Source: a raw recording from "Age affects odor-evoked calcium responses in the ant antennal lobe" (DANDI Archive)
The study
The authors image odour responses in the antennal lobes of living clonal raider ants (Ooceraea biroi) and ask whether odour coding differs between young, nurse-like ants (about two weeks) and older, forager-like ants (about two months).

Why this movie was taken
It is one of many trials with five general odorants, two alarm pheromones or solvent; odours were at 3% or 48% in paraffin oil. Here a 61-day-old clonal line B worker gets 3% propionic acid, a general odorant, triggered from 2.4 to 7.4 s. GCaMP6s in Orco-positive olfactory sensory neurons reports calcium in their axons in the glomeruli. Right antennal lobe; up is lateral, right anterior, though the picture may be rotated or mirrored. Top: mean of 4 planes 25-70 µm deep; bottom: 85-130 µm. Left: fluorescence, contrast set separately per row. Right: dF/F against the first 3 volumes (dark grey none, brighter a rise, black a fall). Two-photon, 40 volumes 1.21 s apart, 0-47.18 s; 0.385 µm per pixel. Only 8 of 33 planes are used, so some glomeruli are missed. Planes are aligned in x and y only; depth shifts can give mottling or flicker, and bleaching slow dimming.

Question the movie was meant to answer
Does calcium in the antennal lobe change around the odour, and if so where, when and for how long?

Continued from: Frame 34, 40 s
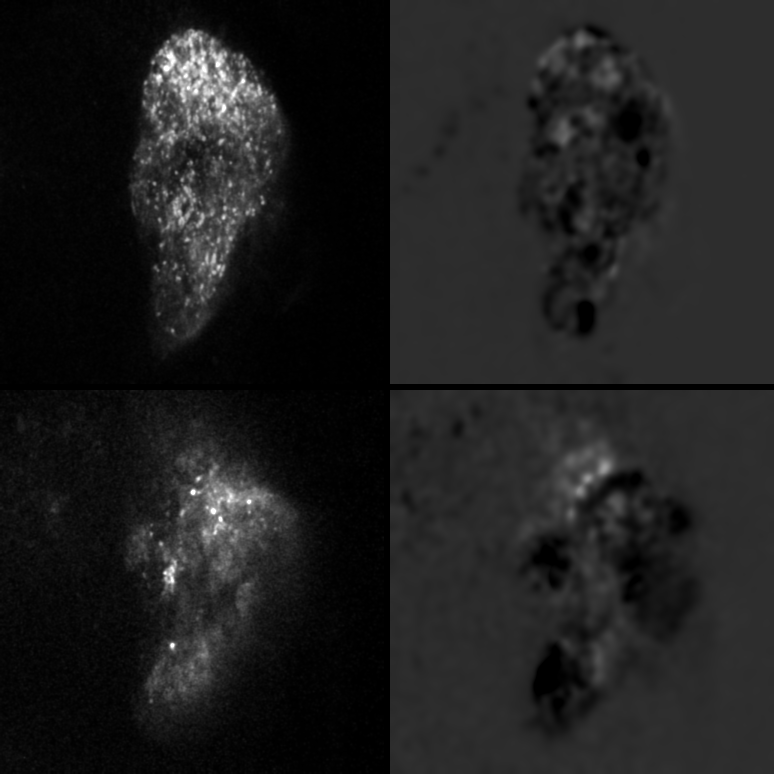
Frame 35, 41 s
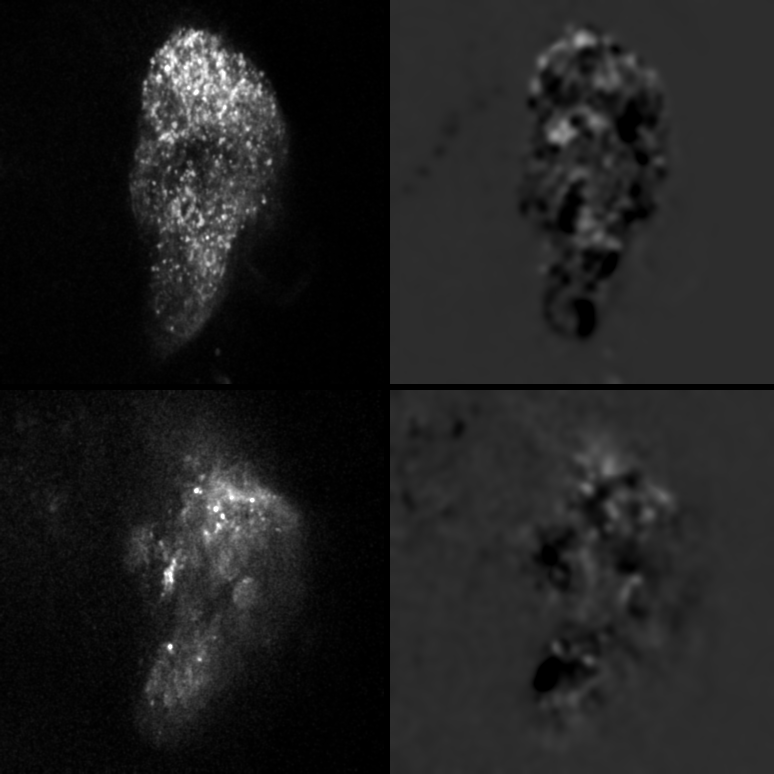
The superficial and deep lobe swap again: deep terminals return toward baseline while superficial mottling rebuilds, and the sensory axons show no calcium rise to propionic acid almost 34 s after offset. The broad deep flank recovers and the fall around the mid-lobe puncta shrinks within one volume, so the widespread inhibition I considered at 40 s is now unlikely. The small, rounded glomerulus regains a crisp outline but brightens only along one border, its fifth pairing with flank recovery since 24 s, which fits a glomerulus moving through the planes. The broad-end spots weaken at the same time, as axon terminals leaving those planes would.

Superficially, the mid-lobe patch brightens and the glomerular outline at the narrow end blurs, while the dark flank patch barely changes, again failing to follow the movement. Faint material outside the lobe also appears beyond the narrow end, further evidence of movement. Opposite changes in successive volumes support tilting or pulsing between planes. The darkest core of the deep narrow-end patch persists, so lower tonic calcium there remains possible but unproven.

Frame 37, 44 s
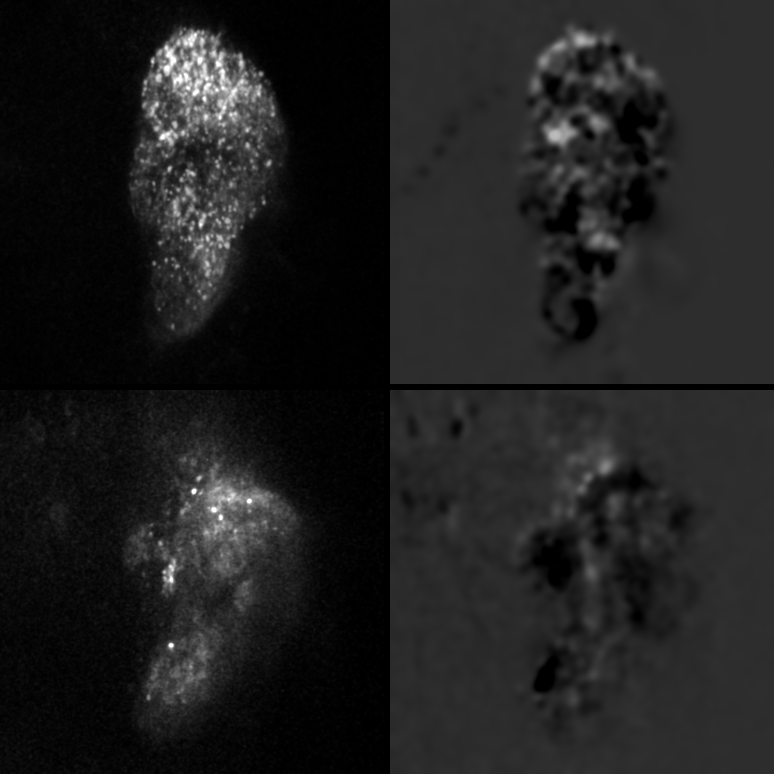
The sensory axons still show no calcium rise to propionic acid about 36 s after offset, and both depths now move away from their starting position. At 42 s the broad deep flank dims, the small, rounded glomerulus loses its outline and the broad-end spots strengthen beside their dark band. By 44 s the flank has recovered only slightly and the spots weaken; the glomerulus area rises by a similar small amount and stays below baseline, so the two still move together.

Around the mid-lobe puncta the deep fall grows through both volumes as the puncta dim in fluorescence, while the narrow-end patch shrinks to a small core. Inhibition could lower terminal calcium locally, but axons leaving the planes as the lobe tilts or deforms explain these mixed changes better.

Superficial mottling changes little at 42 s, then strengthens: the mid-lobe patch brightens as the flank falls broaden, though the flank patch's mean stays about 20% below baseline. Depths that diverged earlier can therefore also drift together.

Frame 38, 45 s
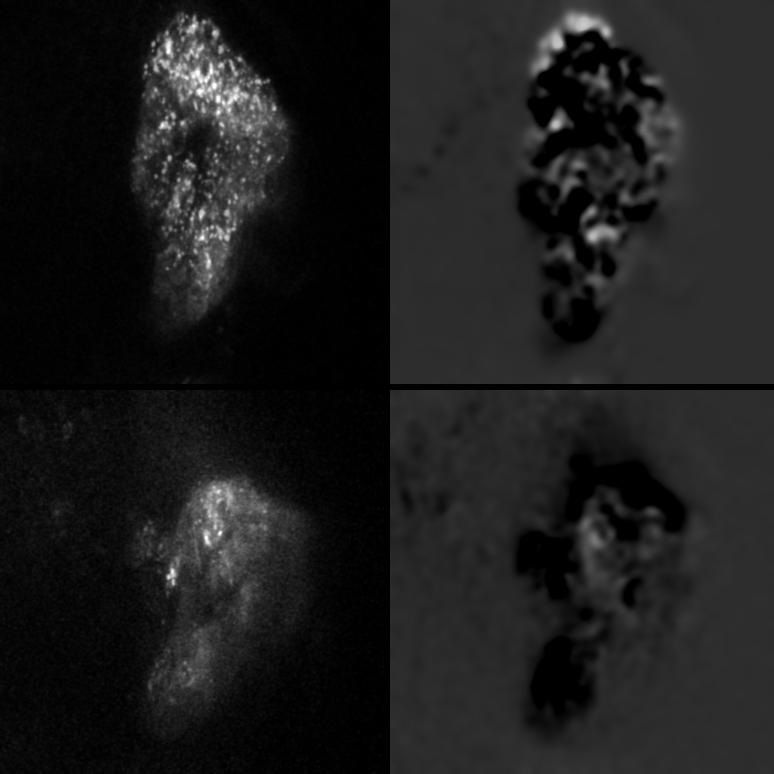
The lobe lurches, in the largest and fastest displacement of the trial, more than 37 s after odour offset; the sensory axons show no identifiable propionic acid response. The ant probably moved, or a strong muscle or gut contraction pushed the brain.

Superficially, the broad end pushes beyond its resting outline, leaving a bright rim, while the narrow tip pulls back and darkens. Many terminals look elongated, probably because the tissue moved between the averaged planes. Deeper, the isolated bright puncta vanish and a different cluster appears inside the broad end, whose border darkens along with most of the narrow end. The small, rounded glomerulus is no longer recognisable. Synchronous inhibition could dim terminals, but could not exchange puncta or reshape the lobe, so tilting or shearing is far likelier.

The superficial mid-lobe patch collapses to a small spot and the dark flank patch breaks up. Neither tells us about calcium, because different terminals now lie in both places. Calcium changes cannot be judged in this volume.

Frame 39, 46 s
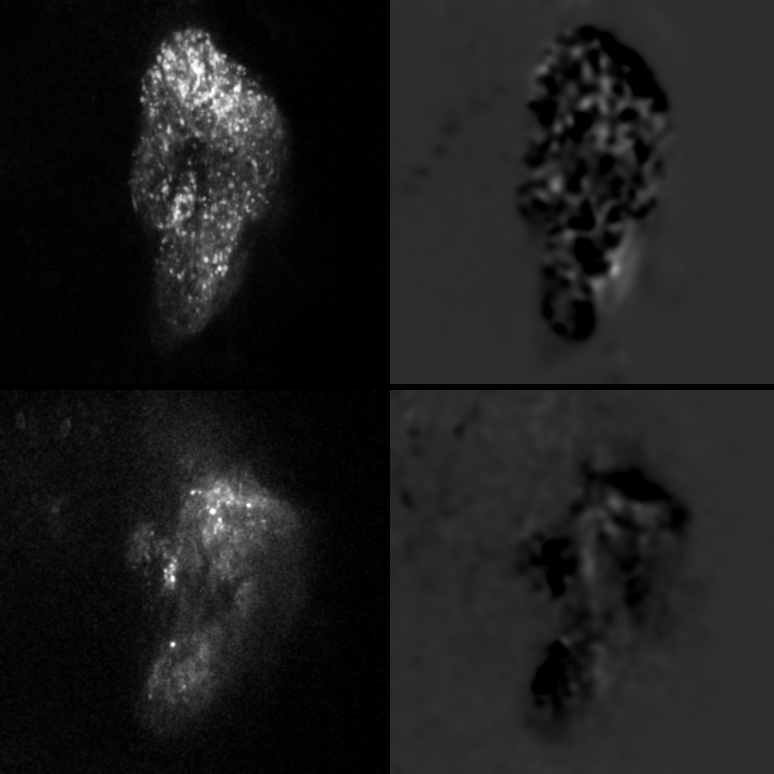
The lobe is recoiling from its lurch but has not regained its resting position, and the sensory axons show no identifiable propionic acid response almost 39 s after offset. Superficially, the broad end draws back inside the outline it had overshot: its bright rim disappears and one shoulder turns dark. Many terminals look rounder again, suggesting that the tissue now moves less between planes. The narrow tip stays dark, while a smooth bright streak appears along its flank. Axons there could be taking in calcium, but the streak follows the lobe's edge and arises during recoil, so displaced tissue is likelier.

Deeper, sharp isolated puncta are visible again, and the falls at the broad-end border and narrow end shrink within one volume. Terminals could recover from inhibition, but the simultaneous change in shape favours elastic recoil or a relaxing muscle or gut contraction. Finely mixed rises and falls still prevent a reliable reading of calcium.

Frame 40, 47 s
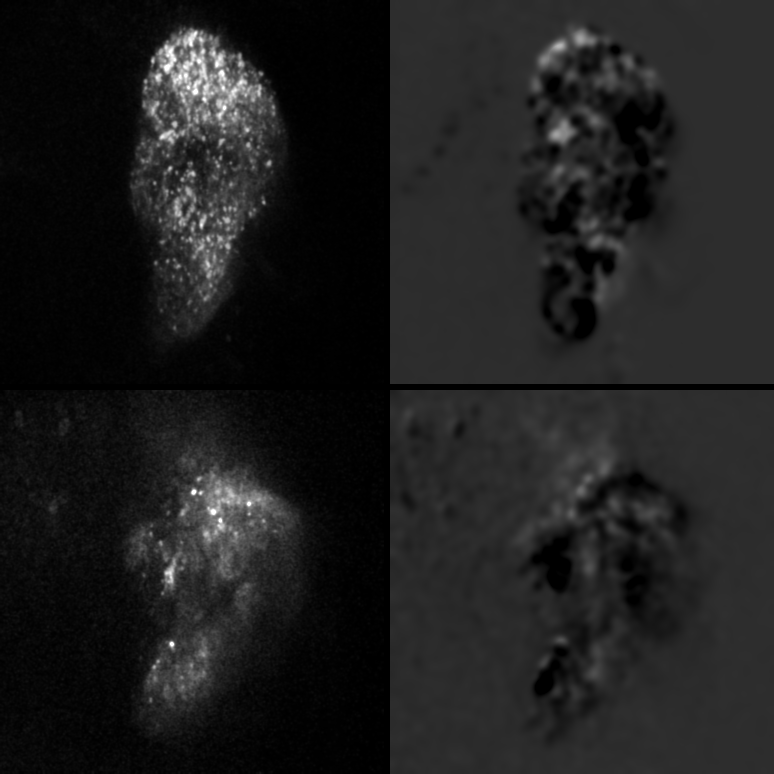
The lobe recoils to about where it lay before the lurch, rather than to its starting position, as the recording ends; no calcium rise to propionic acid is identifiable in the sensory axons almost 40 s after offset. Superficially, the dark shoulder retreats and the streak along the narrow end's flank fades and shortens, supporting displaced tissue. The mid-lobe patch is bright again and the flank patch dark again, both close to their levels before the lurch, as the same terminals re-enter the planes. The narrow tip stays dark.

Deeper, the broad-end border fall weakens, the narrow-end patch shrinks to a small core and broad-end puncta return. The fall around the mid-lobe puncta persists most strongly.

Across this trial, no calcium rise can be tied to the odour. The flank patch is the one change that displacement explains poorly: it began to dim during the odour, deepened for about 10 s after it and partly recovered before the lurch. Calcium probably fell in those terminals, but whether propionic acid caused it is unknown. Weak activation at 3%, detection through unlabelled neurons, unsampled glomeruli or rises masked by movement all remain possible; one trial cannot separate them.

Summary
Orco-positive sensory axons carry odour input from the antenna into glomeruli, where spikes bring calcium into terminals and GCaMP6s brightens. Before the odour, this forager-aged ant's terminals showed dense resting fluorescence without a standout glomerulus. Propionic acid was triggered from 2.4 to 7.4 s, yet no glomerulus brightened convincingly and lastingly. One superficial flank region, about 18 µm across and so glomerulus-sized, dimmed instead: about 10% by 5 s, 24% by 10 s and 35% by 19-25 s, then recovering to about 20% below baseline by 42-44 s. Its surroundings stayed within about 8% of rest. Meanwhile the lobe moved: mottling appeared at 4-5 s, eased by 7 s and returned by 10 s. Superficial tissue drifted to about 28 s, partly returned at 33 s, then drifted again. Deeper, a broad flank repeatedly dimmed and recovered, while a rounded glomerulus came in and out of view, sometimes opposite to superficial changes (40-41 s). At 45 s the lobe lurched and changed shape, then by 47 s recoiled to its displaced position before the lurch, not its starting one.

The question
The movie answers partly. No calcium rise can be tied to the odour. At 7 s, still within the trigger, mottling was low and no glomerulus had brightened, whereas a young ant given 48% ethanol showed responding terminals about half again brighter by then and still raised some 10 s after offset; a strong, widespread rise in the imaged planes is therefore unlikely here. A calcium fall in one flank glomerulus is probable (moderate confidence), beginning at about 4-5 s and lasting to the end with partial recovery. At 7-8 s its puncta kept their resting pattern while dimming, and later its level did not follow the mottling, as displacement should. Its cause is unknown. With 3% ethanol the corresponding region in this ant stayed steady, but in another 3% propionic acid trial it brightened slowly by about a third relative to nearby tissue, well after the odour, so its calcium may also drift spontaneously. The mid-lobe rise followed the mottling closely and is probably displacement. Weak, masked, unsampled or Orco-independent responses remain possible.

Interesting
1. The superficial flank patch dims and slowly recovers. Propionic acid may have lowered its neurons' basal firing, as inhibitory odours do in flies (PMC5676773), or local neurons may have inhibited its terminals; a spontaneous decline is equally open, and a slow depth shift could contribute. The deep narrow-end patch also stays dark, but its puncta change more, so displacement is likelier there. Test: repeat propionic acid and solvent trials with a calcium-insensitive marker and depth registration, and block GABA receptors.

2. The deep flank and rounded glomerulus repeatedly change together between volumes, and the lobe lurches at 45 s. Movement is highly likely; haemolymph pumping, breathing, gut or muscle contraction is a guess. Test: image one plane quickly while filming the body and recording muscle activity.

3. Deep mid-lobe puncta far outshine nearby neuropil at 0 s and, though about a quarter dimmer, still do at 47 s. They could be large axon varicosities, calcium-loaded swellings or age-related autofluorescent granules; I cannot choose. Test: image ants without GCaMP, compare ages, measure emission spectra and examine the same spots by electron microscopy.

